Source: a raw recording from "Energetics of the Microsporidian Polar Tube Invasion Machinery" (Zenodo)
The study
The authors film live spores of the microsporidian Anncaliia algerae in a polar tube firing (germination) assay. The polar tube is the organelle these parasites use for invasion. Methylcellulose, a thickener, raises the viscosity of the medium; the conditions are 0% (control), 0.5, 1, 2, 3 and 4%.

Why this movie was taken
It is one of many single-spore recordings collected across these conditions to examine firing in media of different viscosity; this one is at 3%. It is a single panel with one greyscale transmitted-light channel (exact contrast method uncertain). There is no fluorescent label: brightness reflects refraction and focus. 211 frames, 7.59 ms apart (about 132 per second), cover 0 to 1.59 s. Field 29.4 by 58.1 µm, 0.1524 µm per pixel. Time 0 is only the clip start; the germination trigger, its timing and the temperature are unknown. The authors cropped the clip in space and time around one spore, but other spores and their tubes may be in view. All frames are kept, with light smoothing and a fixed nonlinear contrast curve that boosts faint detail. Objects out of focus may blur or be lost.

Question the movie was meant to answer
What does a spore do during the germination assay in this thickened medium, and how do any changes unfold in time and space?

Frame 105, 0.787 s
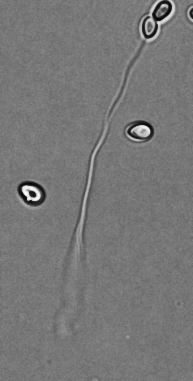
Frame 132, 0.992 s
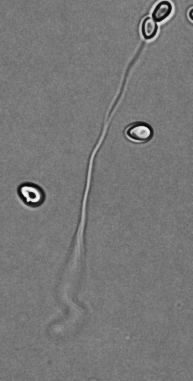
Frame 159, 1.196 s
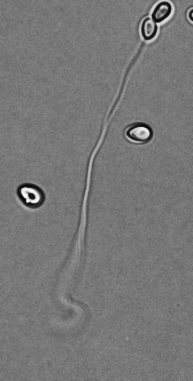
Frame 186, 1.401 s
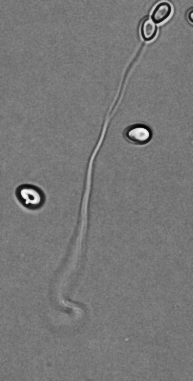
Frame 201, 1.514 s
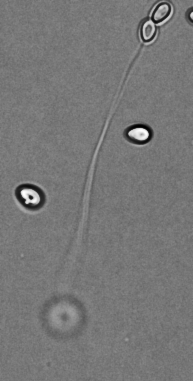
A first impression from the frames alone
Probable sporoplasm appears suddenly at the tip after a pause of about 0.7 s. Seen: the tube largely stops advancing by about 0.69 s and its end only folds until about 1.454 s. A disc then gathers by 1.476 s, and by 1.514 s a round body has replaced the hook and persists to the end. Known from other work: A. algerae tubes have a static phase before cargo emerges. Inference: a long wait followed by release in under 0.1 s suggests a threshold step, such as a closed or folded tip giving way, a plug clearing, or a late rise in pressure, rather than steady squeezing. The terminal hook may itself be the obstruction that opens. The background does not explain what ends the pause, or whether a thicker medium lengthens it.

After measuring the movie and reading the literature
Parasite cargo pops out after a known pause
In two of six filmed microsporidian spores a round body, probably the parasite's cargo, formed within about a tenth of a second at the tip of the fired tube after a pause (about 0.8 s and 1.5 s), a sequence already described for this species.

A microsporidian spore delivers its contents through a tube that it fires. Three tests that the mechanism needs could not be run: cargo is unlabelled, spore shape is not resolved, and no control clip shows release, so the effect of thickener on the pause is untested.

What is seen: in this recording the tube stops advancing quickly by frames 89-92, creeps until about frame 115, then only folds. From frame 194 a round body grows to full contrast by frame 205, about 83 ms, and persists. The pause is 0.77-0.80 s. The first reader's observation is correct, with one reservation: the dark rim below the hook darkened before the step, to over half its final value. That is either the edge of the hook or material already gathering.

A focus jump is unlikely. Focus drifts slowly, but unfired neighbours show no step at release, and no frames are repeated. The display curve is fixed, so it can distort the rise but not create it. Movement in depth of the body itself is not excluded. Tube contrast falls by 43-64% with half-fall at frames 199-200; emptying, tube movement and focus could all contribute.

The step appears in 2 of 6 movies. In 3% Spore 3 the tube stops near frame 46 by eye and the disc rises sharply over frames 249-251, where the clip ends, a pause of about 1.5 s. A diffuse halo precedes it. The other four movies, two at 3% and two controls, show no sudden step; their clips may end too early. I therefore claim abrupt release only for two spores at 3%.

The sequence is already known. PMC7526891 reports, in this species, a static phase of 790 +/- 360 ms, a hooked end and then roughly circular cargo at the tip. This spore lies at that mean and Spore 3 about two of the quoted spreads above it. The source paper says nuclei pause within the tube and are then abruptly expelled, and proposes buckling or bubble formation as the push.

A threshold-like step is supported in two spores. The more specific idea, that the hook is an obstruction that opens, has no direct support: the hook outline remains while the disc forms, and in Spore 3 the bent end persists under the body. The body's early start relative to tube dimming is the one measurement in its favour. The source authors' late push is likewise untested here, and no step in spore size or travelling edge was found.

What remains is small: an 83 ms rise time in one spore, and whether the body first leaves the tube at the step or material outside then rounds up.

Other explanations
1. Tip gate (closed or folded tip, or plug, gives way): about 20%. For: the body starts 3-4 frames before the fast fall in tube contrast. Against: the hook outline remains while the disc forms (frames 194-199), and in Spore 3 the bent end persists beneath the body. No direct test is possible without a label.
2. Material already outside (slow leak) that suddenly rounds up: about 25%, compatible with cargo. For: the lower dark rim darkens over frames 141-184, before the step, a faint grey rim is visible, and Spore 3 has a diffuse halo from about frame 145 and a small rise over frames 243-248. Spore 5 forms only a faint halo. Against: template score never above 0.09 before the step; the rim may belong to the hook.
3. Body present throughout, out of focus, and brought into view: about 5%. For: slow focus drift is real, and the final disc is defocused. Against: no step in neighbours. Local movement of the body in depth is not excluded.
4. Tube end seen end-on: under 5%; the body is much wider than the tube and persists.

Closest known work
Nearest: PMC7526891 (opened): same species, three phases, static phase 790 +/- 360 ms, distal hook, circular cargo that stays attached at the tip, nuclei pausing in the tube in all seven movies. Same sequence; the main delay matches. Left over: only the frame-by-frame rise time of the body (about 83 ms, one spore measured to plateau) in 3% methylcellulose, for which I found no printed value in the passages read.
PMC10942582 (opened): the source; abrupt expulsion after a pause and proposed drivers; no delay-versus-viscosity result found.
PMC10931468 (opened): V. necatrix, elongation then stasis during sporoplasm passage; other species.
PMC10865828 (opened): N. bombycis, sporoplasm as a droplet at the tip, parachute-like then round later; other species, over minutes; relevant to the rounding rival.
PMC10229552 (abstract only): PTP3 missing from the end of the A. algerae tube; no release timing.

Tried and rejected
First scripts failed on an image library and were redone. The first template score for Spore 3 was dominated by a neighbouring spore and poor alignment, so it was replaced by core-minus-ring contrast. A contrast series for Spores 3 and 5 failed with a coding error; Spores 5 and 4 therefore have visual evidence only. In the two controls a late-minus-early difference picked out the spores, not a disc, so their absence is also by eye. Fixed-row tube positions in a check jumped between objects and are not used. A travelling edge in the tube was sought and not found. Tube dimming at y 85-100 began long before release with slow focus drift and is not counted. The region-mean and bright-area series grew from 1.3 to about 4.5-5 um2 by frames 150-170 and fell to about 2.8 before the step; this includes hook folding and does not separate leak from tube.

